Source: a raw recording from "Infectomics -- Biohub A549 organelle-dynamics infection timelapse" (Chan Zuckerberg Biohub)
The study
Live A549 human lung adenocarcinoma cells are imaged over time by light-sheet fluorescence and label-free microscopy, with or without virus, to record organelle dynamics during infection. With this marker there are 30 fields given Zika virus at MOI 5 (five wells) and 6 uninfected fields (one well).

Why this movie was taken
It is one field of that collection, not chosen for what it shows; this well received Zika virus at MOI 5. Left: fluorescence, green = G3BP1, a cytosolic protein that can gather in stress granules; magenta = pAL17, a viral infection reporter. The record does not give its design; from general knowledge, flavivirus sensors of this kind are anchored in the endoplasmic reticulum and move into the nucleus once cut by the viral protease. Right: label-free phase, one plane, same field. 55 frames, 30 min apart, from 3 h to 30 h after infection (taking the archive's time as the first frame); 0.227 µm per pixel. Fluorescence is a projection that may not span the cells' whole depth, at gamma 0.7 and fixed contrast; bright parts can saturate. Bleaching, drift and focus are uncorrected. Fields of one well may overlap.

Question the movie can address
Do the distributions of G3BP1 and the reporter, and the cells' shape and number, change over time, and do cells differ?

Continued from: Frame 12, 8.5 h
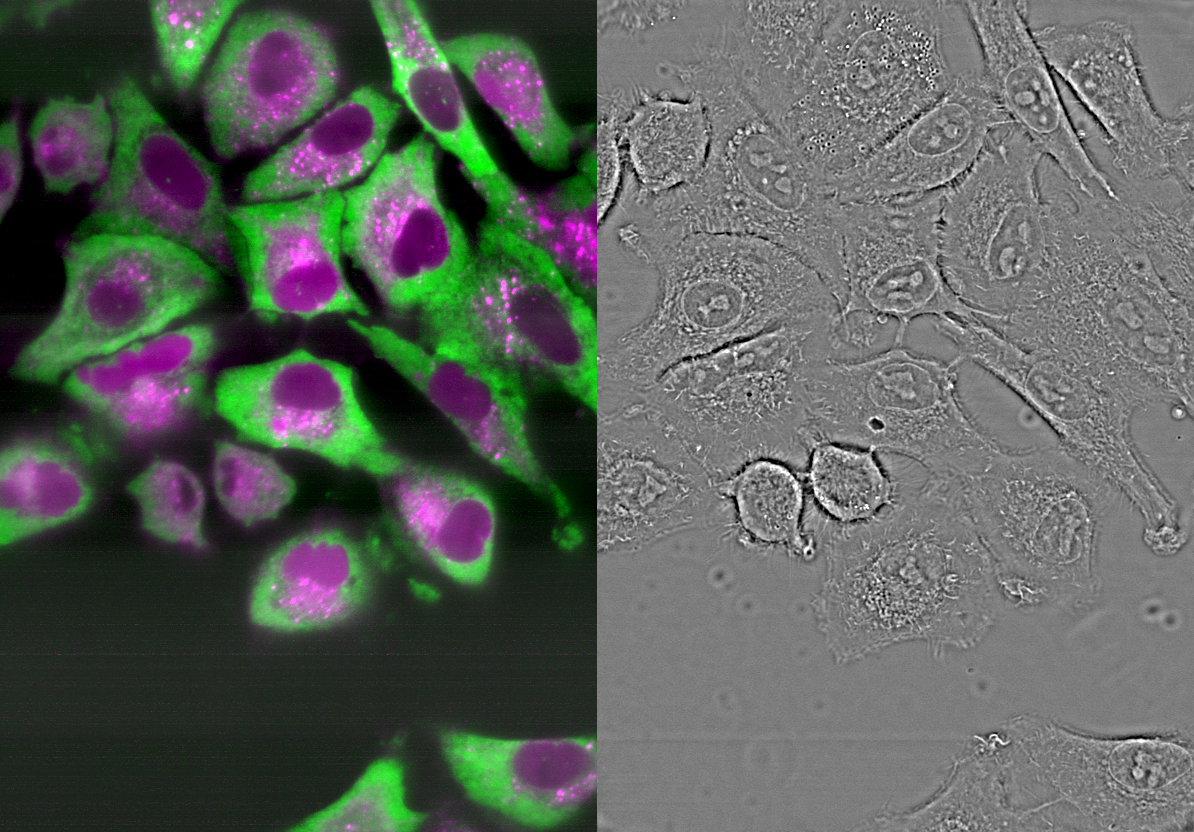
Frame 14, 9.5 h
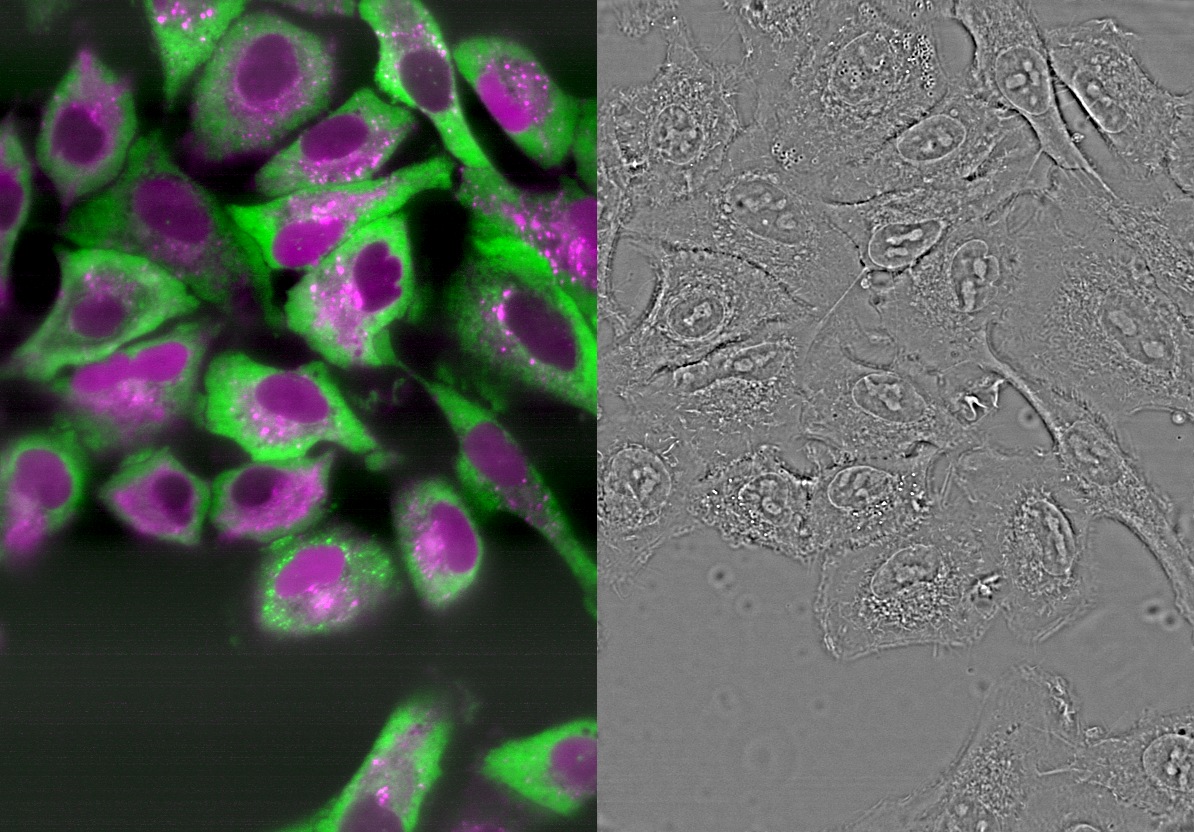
The lower isolated cell has probably started a stress-granule response, the first convincing one here. Its G3BP1 was still diffuse at 9 h, but by 9.5 h it has condensed into many small dots throughout the cytoplasm, separate from the reporter clusters beside the nucleus. Condensation within 30 min fits stalled translation, perhaps through PKR sensing viral RNA. In other work Zika limits granule assembly, and only a minority of infected cells carry granules (PMC6613768), so one responder among diffuse neighbours is not surprising. The same cell's nuclear reporter has kept climbing since 8.5 h, which strengthens the case for viral cleavage, though one cell cannot prove the link. It remains flat and attached.

The far upper-right cell also has a brighter nucleus, but its puncta carry reporter and its G3BP1 is diffuse, so they are vesicles rather than granules. The small neighbour's nucleus stays reporter-rich while its G3BP1 also remains diffuse, so the two signals need not appear together. The large cell's nucleus stays dim; it has relobed as that cell crawls into the gap.

Both recently divided pairs have respread. The lower daughters' nuclei exclude both labels, so division alone does not leave a reporter-rich nucleus.

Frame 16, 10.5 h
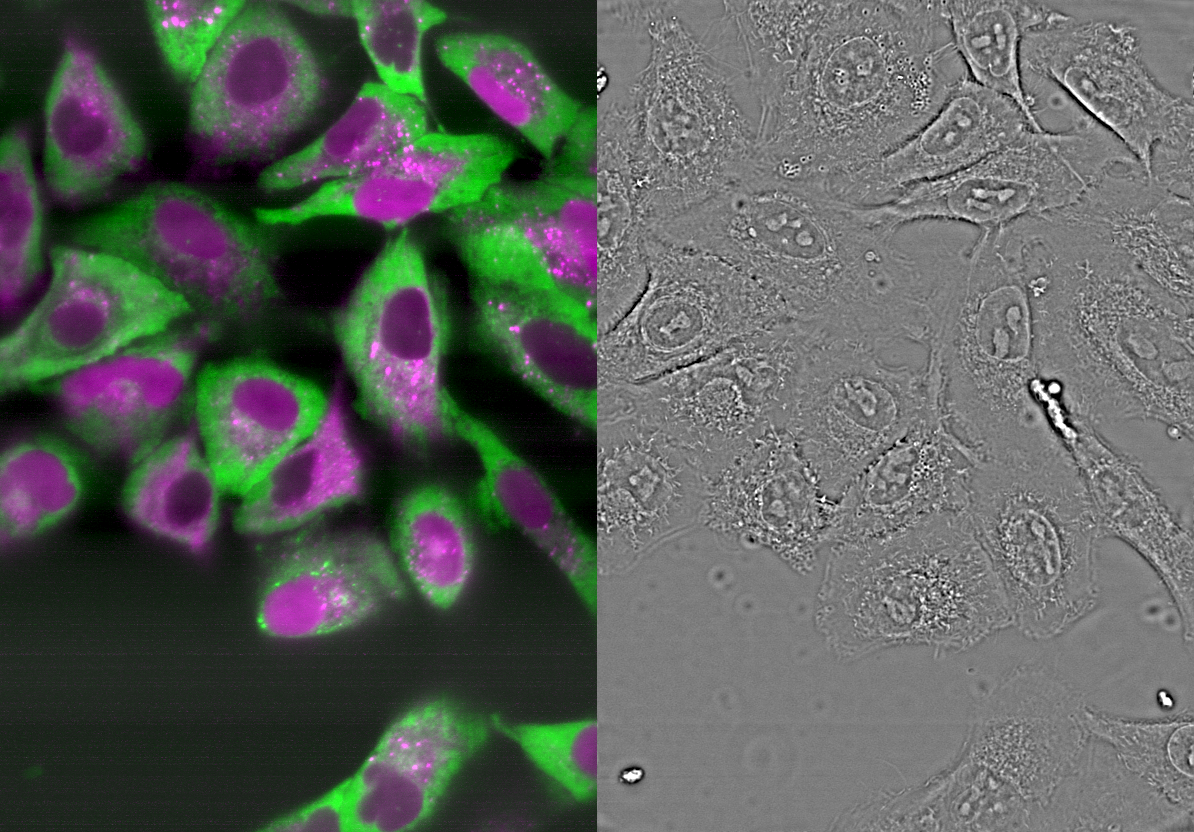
The lower isolated cell still holds condensed G3BP1 an hour after its granules appeared, so the response persists through both later frames. Its dots lie increasingly beside the nucleus, and its diffuse G3BP1 looks dimmer; granules may be merging or moving inward, though thinning or focus could contribute. Its nucleus has shifted to one side and remains strongly reporter-rich, supporting cleavage rather than brief overlap. The cell stays flat and attached.

Other responses are uneven. The left-edge cell and the reporter-rich neighbour above it have bright nuclei without clear G3BP1 granules, as does the far upper-right cell. The latest daughters' nuclei remain dim.

The large cell has elongated downward, leaving only a narrow contact with the cell above and reopening space beside it. Its nucleus lost its lobes progressively, while its reporter vesicles came to lie below it; redistributed tension or organelle crowding probably allowed this smoothing. Its nucleus still excludes most reporter.

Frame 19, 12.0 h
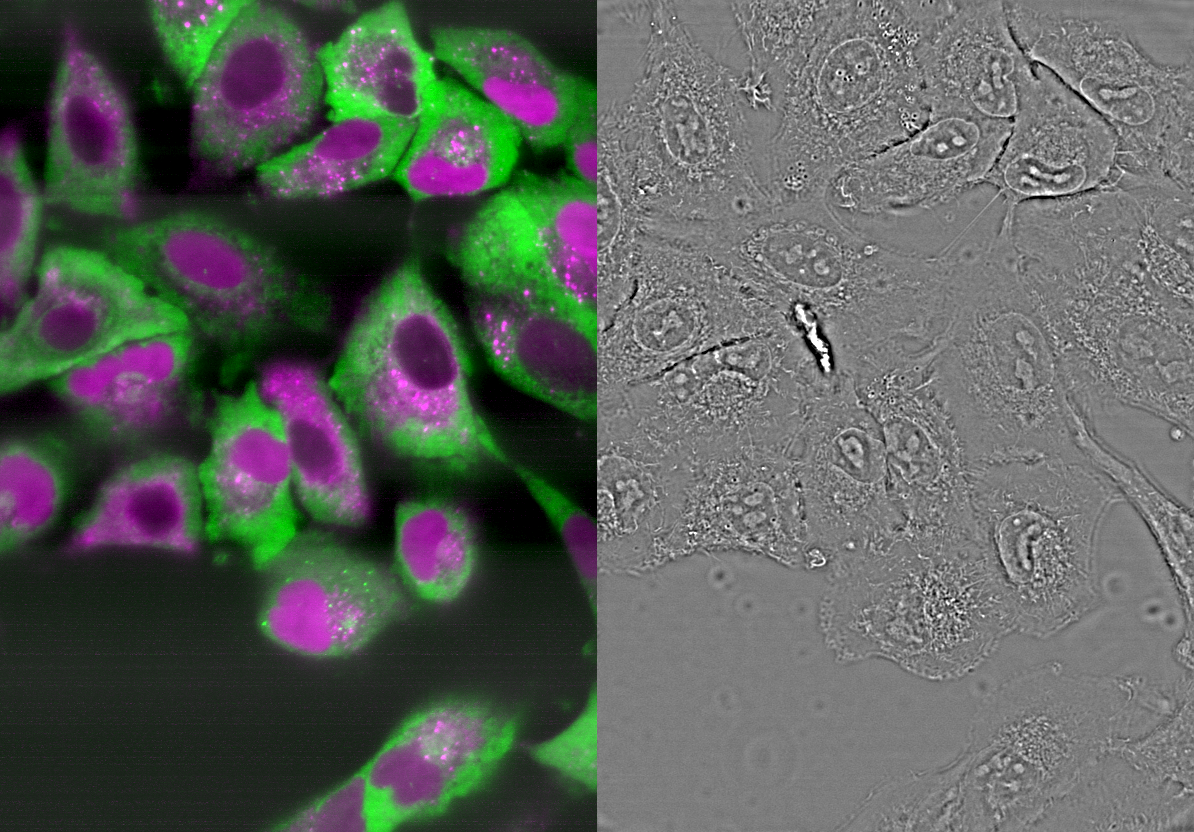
Viral cleavage is probably becoming evident in more cells, and several affected nuclei are being reshaped. The granule-bearing lower cell, its right-hand neighbour, the left-side cell and one of the upper pair all have strongly reporter-rich nuclei. The last three nuclei now curve around a reporter-containing perinuclear mass. In other Zika work, ER remodelled into replication compartments gathers there and indents the nucleus, so the same may be happening here. The large cell's earlier lobing with a dim nucleus warns that indentation alone is not specific to infection.

G3BP1 dots persist in the granule-bearing cell 2.5 h after they appeared, again scattered, while most reporter-rich nuclei belong to cells with diffuse G3BP1. The large cell and the lower daughters still have dim nuclei, so responses remain uneven.

The upper-pair cell thinned its long tail to a stalk by 11 h and had reeled it in by 12 h. The beaded G3BP1-rich tip was probably retracting cytoplasm, not stress granules.

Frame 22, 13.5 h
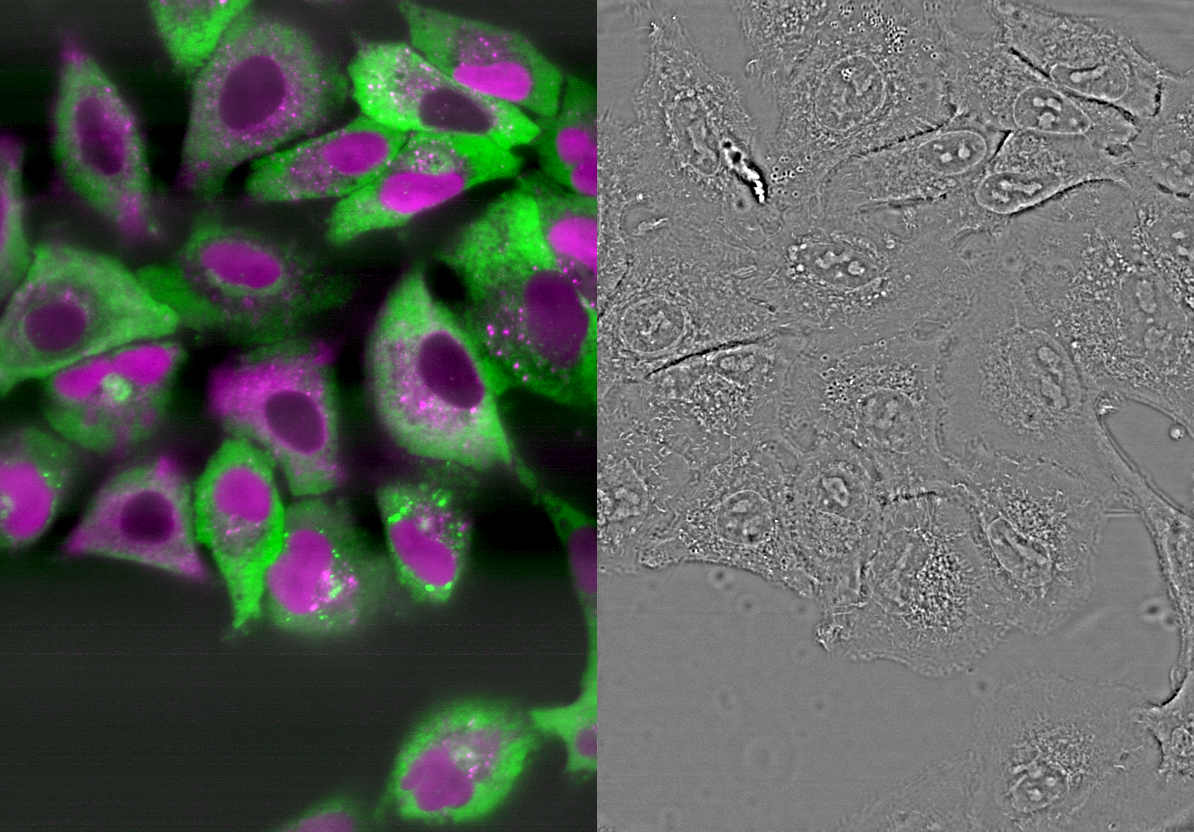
A second cell has mounted a clear stress-granule response. The right-hand neighbour of the first granule-bearing cell kept diffuse G3BP1 through 12.5 h. By 13 h its G3BP1 had condensed into bright dots around the periphery, which persist as its diffuse pool dims. Its nucleus was already reporter-rich at 12 h, so, as in the first cell, probable cleavage came before condensation. That order fits viral RNA and protease building up before a sensor such as PKR stalls translation. The first cell's granules are now brighter and clustered beside its nucleus.

The left-side cell showed small G3BP1 dots at 13 h that largely faded by 13.5 h, while a G3BP1-rich patch remains in its nuclear hollow. G3BP1 may be gathering near viral replication membranes there, but this is a guess.

The upper-pair cell blebbed and then spread a smooth lamella; its outlying G3BP1 dots were blebs. The large cell and lower daughters still have dim nuclei and diffuse G3BP1, so responses remain uneven.

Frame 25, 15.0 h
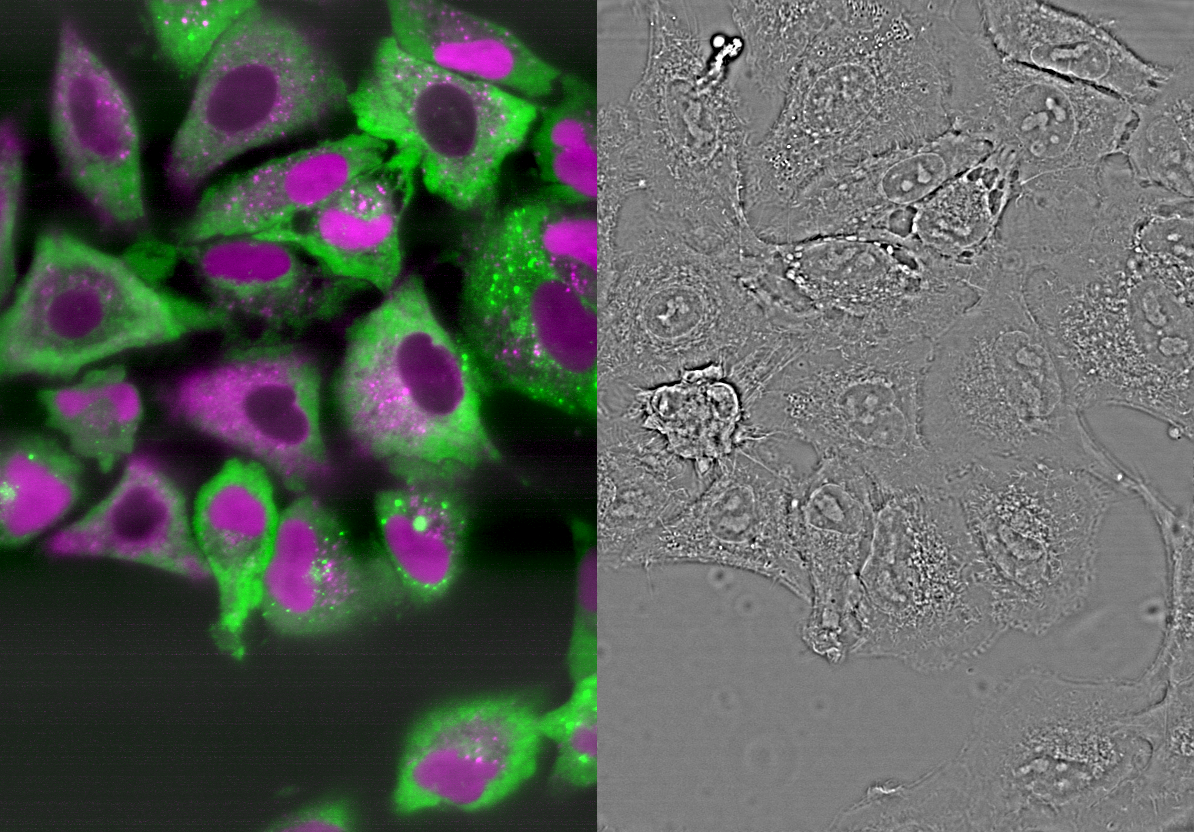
The left-side cell has abruptly collapsed, the strongest sign so far of virus-induced damage. The G3BP1 patch in its nuclear hollow brightened through 14.5 h and its small dots returned, so their earlier fading was not recovery. By 15 h the cell is shrunken and ragged, with the patch and dots gone and both labels dimmer, perhaps because its membrane has leaked. Its nucleus remains discernible, arguing against mitosis, but earlier blebbing reversed here, so death needs confirming.

More cells are condensing G3BP1. The top-edge cell has granules from 14 h, and the broad right-edge cell, diffuse at 13.5 h, is studded with them by 15 h. In the second granule-bearing cell, peripheral dots have given way to one large body beside the nucleus, probably through fusion or transport.

The upper-pair cell with the curved nucleus has contracted, leaving retraction strands and a cluster of reporter vesicles. The large cell has an indented but still dim nucleus and a few marginal G3BP1 dots, too few to call a response.

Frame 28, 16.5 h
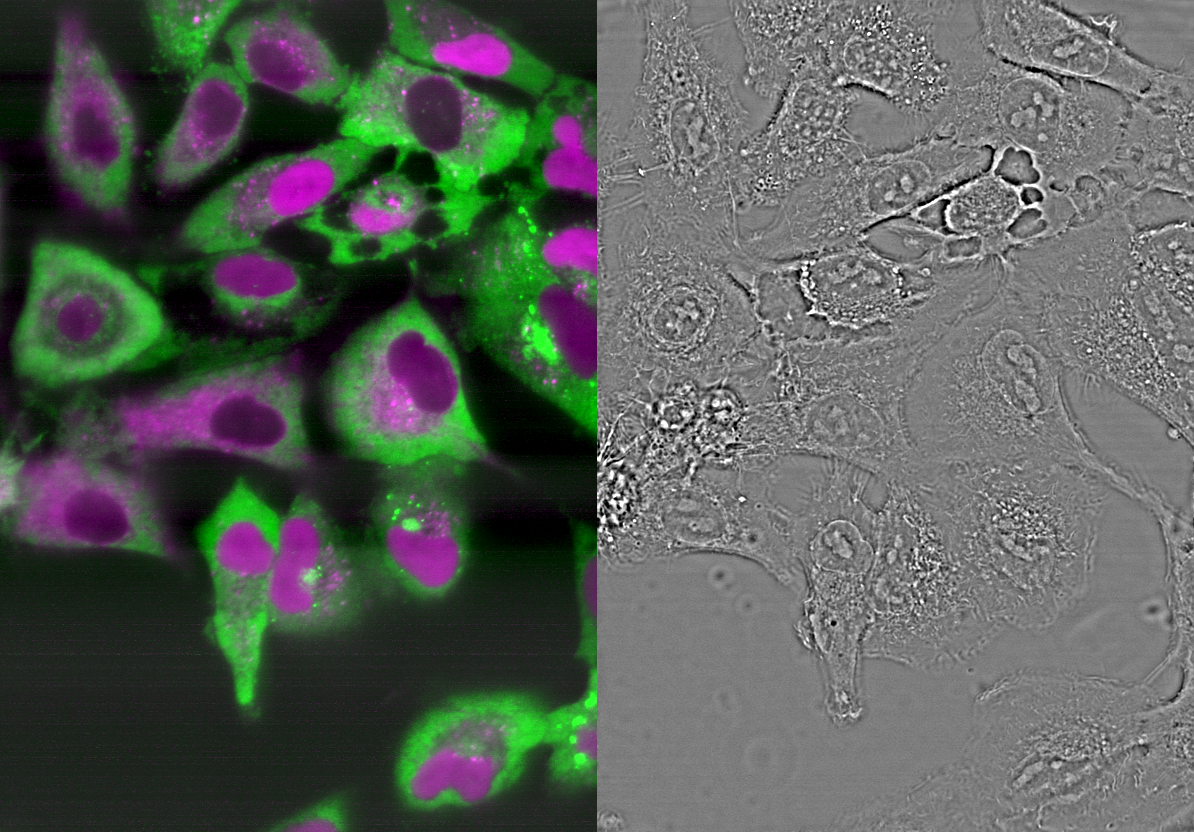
Virus-associated damage is spreading, while cells with little nuclear reporter can still divide. The left-side cell did not recover: it broke into rounded bodies and lost its distinct reporter-rich nucleus, confirming death. A left-edge neighbour with a reporter-rich nucleus and G3BP1 patch was intact at 15.5 h, collapsed by 16 h and is now ragged too. Both probably carried advanced infection, and both failed within about 30 min.

The contracted upper-pair cell has become riddled with growing, label-free spaces separated by G3BP1-rich strands. They may be swelling vacuoles, which Zika induces from ER in other epithelial cells, or gaps opened by retraction. Its nucleus still curves around a ring-like mass.

Above it, a cell with a dim nucleus rounded by 15.5 h, divided by 16 h and respread as two daughters.

The right-edge cell's scattered G3BP1 dots gave way to larger clusters, probably by coalescence. The first granule-bearing cell's nucleus is now deeply pinched beside a G3BP1 patch.

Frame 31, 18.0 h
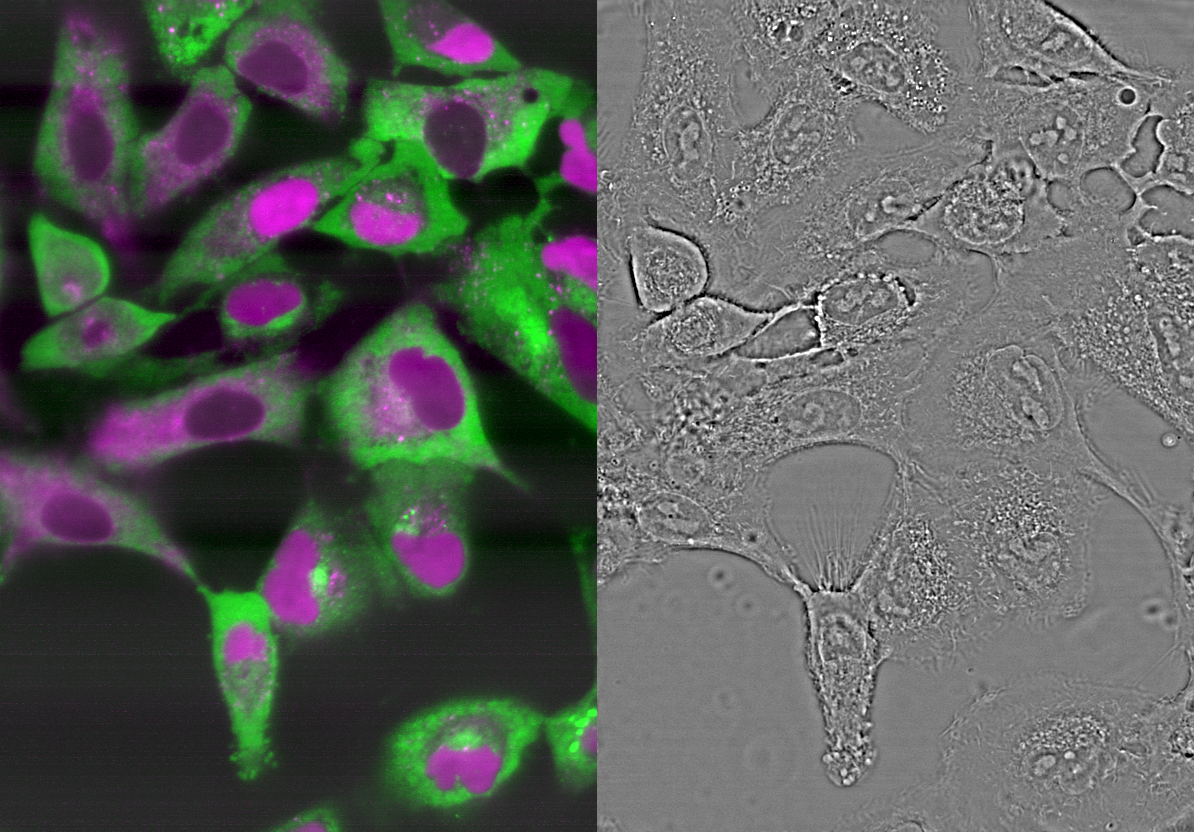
Several responses are proving reversible. The contracted upper-pair cell stayed riddled with spaces through 17.5 h, but by 18 h had become continuous, G3BP1-rich cytoplasm around its curved, reporter-rich nucleus. This weakens the idea of terminal vacuolation at 16.5 h; spaces between strands that then refilled fit better, though vacuole emptying is possible.

Stress granules may be dissolving too. The right-edge cell lost most of its G3BP1 dots as its cytoplasm became more evenly labelled, while its reporter puncta stayed visible, so blur alone is unlikely. The second granule-bearing cell's large body broke up or faded after 17 h. Renewed translation or viral suppression of granules could explain both.

The triangular left cell, with a relatively dim nucleus, entered mitosis by 17.5 h and was two daughters by 18 h. The bright lower cell crawled away, reeling in its tail.

In the lowest cell, G3BP1 increased within the hollow of its lobed, reporter-rich nucleus, probably beside remodelled membranes. The large cell's nucleus looks slightly reporter-richer, suggesting possible delayed cleavage.

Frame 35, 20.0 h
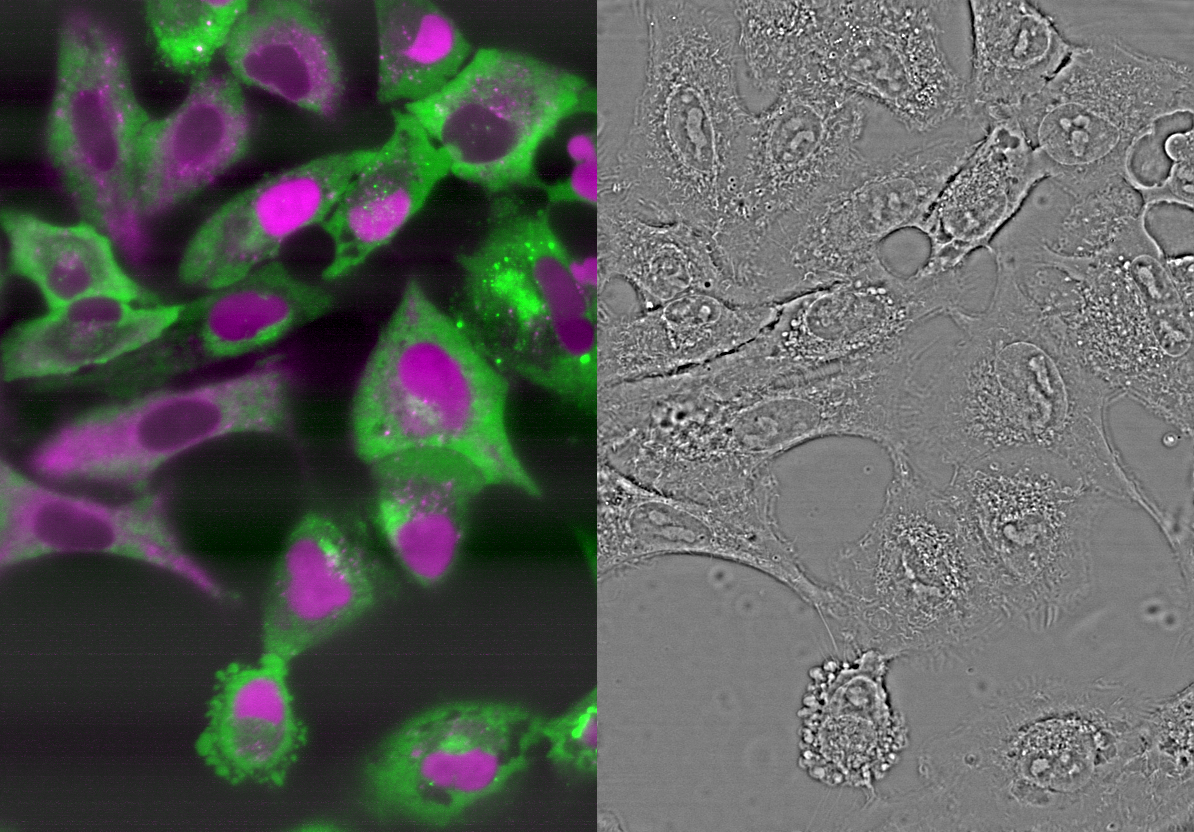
Stress granules are coming and going within cells. The right-edge cell had lost most of its G3BP1 dots by 18 h. Larger dots reappeared by 19.5 h and persist at 20 h as its diffuse pool dims, so the earlier clearing was not lasting recovery. The lowest cell condensed G3BP1 by 18.5 h, kept the dots at 19 h and had largely dispersed them by 19.5 h. Hepatitis C-infected cells show similar oscillations, driven by PKR-dependent stalling and restart of translation; the same may apply here.

The large cell's nucleus gained reporter progressively while smoothing its lobes. Nearby nuclei stayed dim, so delayed cleavage is now probable.

The bright lower cell elongated by 19 h, contracted by 19.5 h and is now rounded and covered in blebs. Its reporter-rich nucleus remains distinct, so death is not yet established. The upper-pair cell narrowed and again showed label-free spaces between strands. The left daughters have respread with dim nuclei.

